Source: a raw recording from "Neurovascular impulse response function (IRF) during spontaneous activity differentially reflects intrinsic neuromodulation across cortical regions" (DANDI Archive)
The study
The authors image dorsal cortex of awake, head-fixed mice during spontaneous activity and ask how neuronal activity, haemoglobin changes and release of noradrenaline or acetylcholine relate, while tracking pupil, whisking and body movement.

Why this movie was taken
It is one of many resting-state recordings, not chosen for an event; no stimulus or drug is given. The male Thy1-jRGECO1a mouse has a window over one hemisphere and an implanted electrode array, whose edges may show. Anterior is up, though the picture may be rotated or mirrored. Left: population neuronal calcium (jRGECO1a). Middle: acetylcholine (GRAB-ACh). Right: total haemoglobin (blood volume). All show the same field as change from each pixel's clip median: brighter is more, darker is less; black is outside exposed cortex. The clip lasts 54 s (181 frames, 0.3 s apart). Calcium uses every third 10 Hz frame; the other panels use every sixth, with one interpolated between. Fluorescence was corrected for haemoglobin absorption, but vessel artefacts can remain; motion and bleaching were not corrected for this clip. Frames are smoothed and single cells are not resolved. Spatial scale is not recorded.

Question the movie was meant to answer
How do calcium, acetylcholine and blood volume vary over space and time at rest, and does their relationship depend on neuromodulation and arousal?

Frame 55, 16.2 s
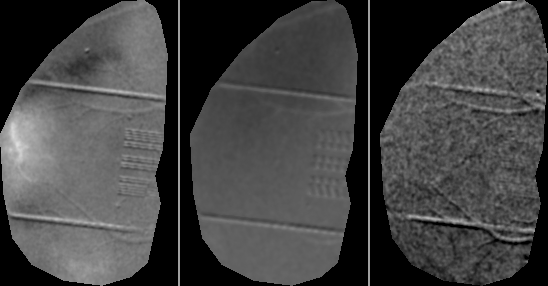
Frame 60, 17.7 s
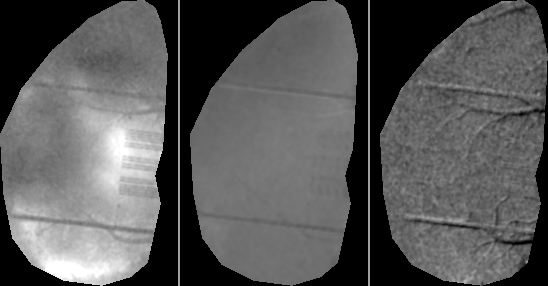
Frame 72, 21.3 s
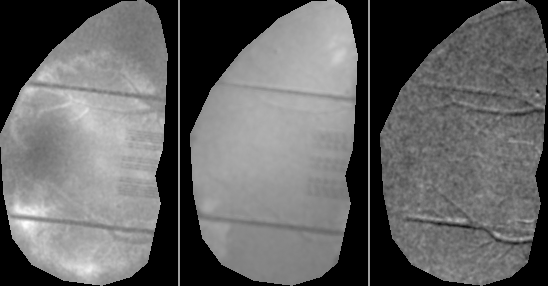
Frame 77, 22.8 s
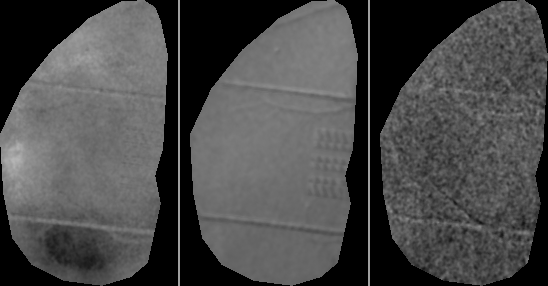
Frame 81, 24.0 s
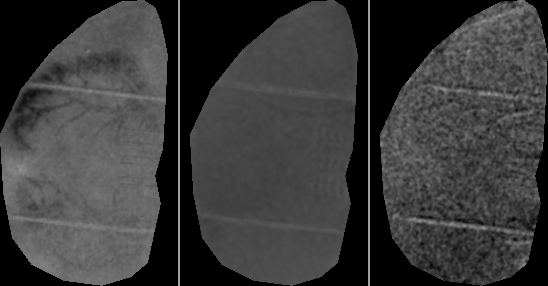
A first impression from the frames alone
Lateral flares are repeatedly followed about 0.6 s later by frontolateral collapse. Seen in frames and notes: lateral neurons flare at 15.9-16.2, 22.8-23.1, 28.2 and 50.7 s. Frontolateral calcium is then strongly depressed at 16.8, 23.4-24.0, 28.8-29.1 and 51.3-51.9 s. At 46.2 s the lateral flare and the frontolateral lull coexist. The notes describe each lull alone and never link it to a preceding flare. Inference: a strong lateral volley may recruit feed-forward inhibition, or exhaust recurrent excitation downstream, and tip frontolateral cortex into a down-state, so the lull would be triggered rather than a passive loss of drive. The flare at 34.2 s is a counterexample, because activity then spreads into the arc. Acetylcholine was at its minimum and about to rise at that time, so the outcome may depend on state.

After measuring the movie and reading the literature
Lateral flares do not reliably trigger frontal silence
In one resting mouse four bright bursts at the side of the cortex are followed by a dark lull in front, but two of those lulls had begun by the burst itself, the burst area goes dark too, and none of four clips shows lulls reliably more often after bursts; lulls instead cluster when acetylcholine is low.

What came out against the claim, first: lulls are not reliably commoner after lateral flares in 4 of 4 clips tested, and the causal test cannot be run from these files.

The reader proposed that calcium bursts at the lateral edge of cortex trigger, about 0.6 s later, a collapse in the frontolateral arc. All four listed sequences are in the pixels. In 2 of 4, at 16.2 and 28.2 s, the arc is already low in the flare frame after its own peak one frame earlier. In 4 of 4 the flaring area collapses too, and at 28.8 s it is deep in the lull (-5.6%) while the arc is hardly changed (-0.9%). This is not an active source silencing a passive target. The two areas move together (zero-lag r=0.71), and their post-flare minima correlate at 0.84.

In the main movie 8 of 16 flares are followed by an arc lull, against 32% by chance (p=0.056). The mean dip is nominally deeper than shifted times at three thresholds (p=0.025-0.050), but before-after asymmetry is not significant. Eighteen other choices of region and detector give p=0.056-0.44. Matching for acetylcholine gives p=0.23, though that match may over-correct. The same mouse's second clip gives p=0.85, and two other mice 0.25 and 0.94. The second clip could miss dips under 1.5 SD. Lateral calcium predicts a higher arc later, opposite to the proposal.

Lulls do sort by state. The arc is more often below -1 SD in the low than the high acetylcholine third in 3 of 3 clips from two mice (32 v 0%, 48 v 0%, 18 v 5%; p<0.01 each). Fast variability follows in only 2 of 3. State is not the whole story: the flare at the lowest acetylcholine, 34.2 s, was followed by arc activation. This is association; cause, mechanism and down-state identity are untested.

Arc calcium correlates modestly with total haemoglobin (r=0.34-0.45), but frame-to-frame changes do not, so haemoglobin correction is unlikely to make the fast lulls; the vessel-like outline may still be optical. Taking every third frame could alias a faster rhythm into an apparent 0.6 s sequence.

Stronger low-frequency fluctuation with disengagement and small pupils, with the largest engagement effect in somatomotor cortex, is known (PMC7758730). Excitation-triggered down-states are theoretically possible (PMC6554409), but nothing new is demonstrated here. The source paper could not be found; its abstract reports nothing of the kind.

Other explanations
1. Flare triggers a downstream frontolateral down-state by inhibition or exhaustion (the reader's idea). For: four examples; p=0.025-0.050 at three thresholds in this movie; 6 of 8 lulls preceded by a flare; Levenstein's model allows it. Against: no significant excess in 18 further variants or in 3 of 3 other clips; positive, not negative, lateral-to-arc prediction; arc already low in the flare frame in 2 of 4; the flaring area collapses in 4 of 4. About 10%. The causal test (stimulating lateral cortex, recording spikes) cannot be run here.

2. Each region falls after its own peak. For: the arc peaks at 15.9 and 27.9 s before falling. Against: own-peak-triggered falls are not beyond shift nulls (lateral p=0.056 and 0.68; arc 0.81 and 0.94). About 10%.

3. Optical or processing artefact. For: the lull has a fixed vessel-like outline, electrode edges show motion, and arc calcium correlates with arc total haemoglobin (r=0.34, 0.40, 0.45 at lag 0). Against: frame-to-frame changes are uncorrelated with haemoglobin changes (r=0.08, 0.04, -0.01), and some very dark frames have faint edges (frame 100). About 10% for the amplitude; probable for the fine outline.

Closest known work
Nearest, opened: PMC7758730, widefield calcium in mice. Same: low-frequency (3-6 Hz) fluctuations grow with disengagement and small pupil, with the largest engagement effect in somatomotor cortex. Differs: tasks, no acetylcholine, no flare-lull pairing. Left as new after it: nothing demonstrated.

PMC6554409 (opened): Levenstein 2019, rat NREM sleep plus model. Same: excitatory input can recruit inhibition and force a network into a DOWN state; DOWN states can be local in light NREM. Differs: single-population model, no widefield, no lateral-to-frontal sequence.

PMC8285666 (opened): whisker-evoked excitation with transient suppression of orofacial sensorimotor cortex. Same: excitation and suppression in neighbouring sensorimotor areas. Differs: stimulus-evoked, strengthened by training, within about 170 ms.

PMC12632314 (not opened): induced ON/OFF periods in awake mice.

PMC10238096 (not opened): cholinergic and noradrenergic axons track behavioural state.

PMC11177117 (not opened): widefield method.

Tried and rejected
Flare-triggered averages, three thresholds, circular-shift nulls. Mirror and own-peak tests, ACh-matched nulls. Lagged regression, lull-triggered test, two further mice, injected-dip control. Eighteen region/detector variants per clip of this mouse. ACh-third comparison with shift null in three clips, haemoglobin correlation, joint pre-lull brightening. The 1.2 s pre-lull brightening seen in averaged maps was rejected: p=0.26 and 0.37. Consecutive identical calcium frames: none. Multiple tests were not corrected.

Could processing have produced it? Taking every third 10 Hz frame can alias a faster rhythm into apparent 0.6 s sequences; not testable here. Clip-median subtraction cannot create order in time, but "flare" and "lull" are relative to it. Half of the ACh frames are interpolated, which smooths ACh but not calcium. Excerpting: 54 s was taken from a 10-minute run.

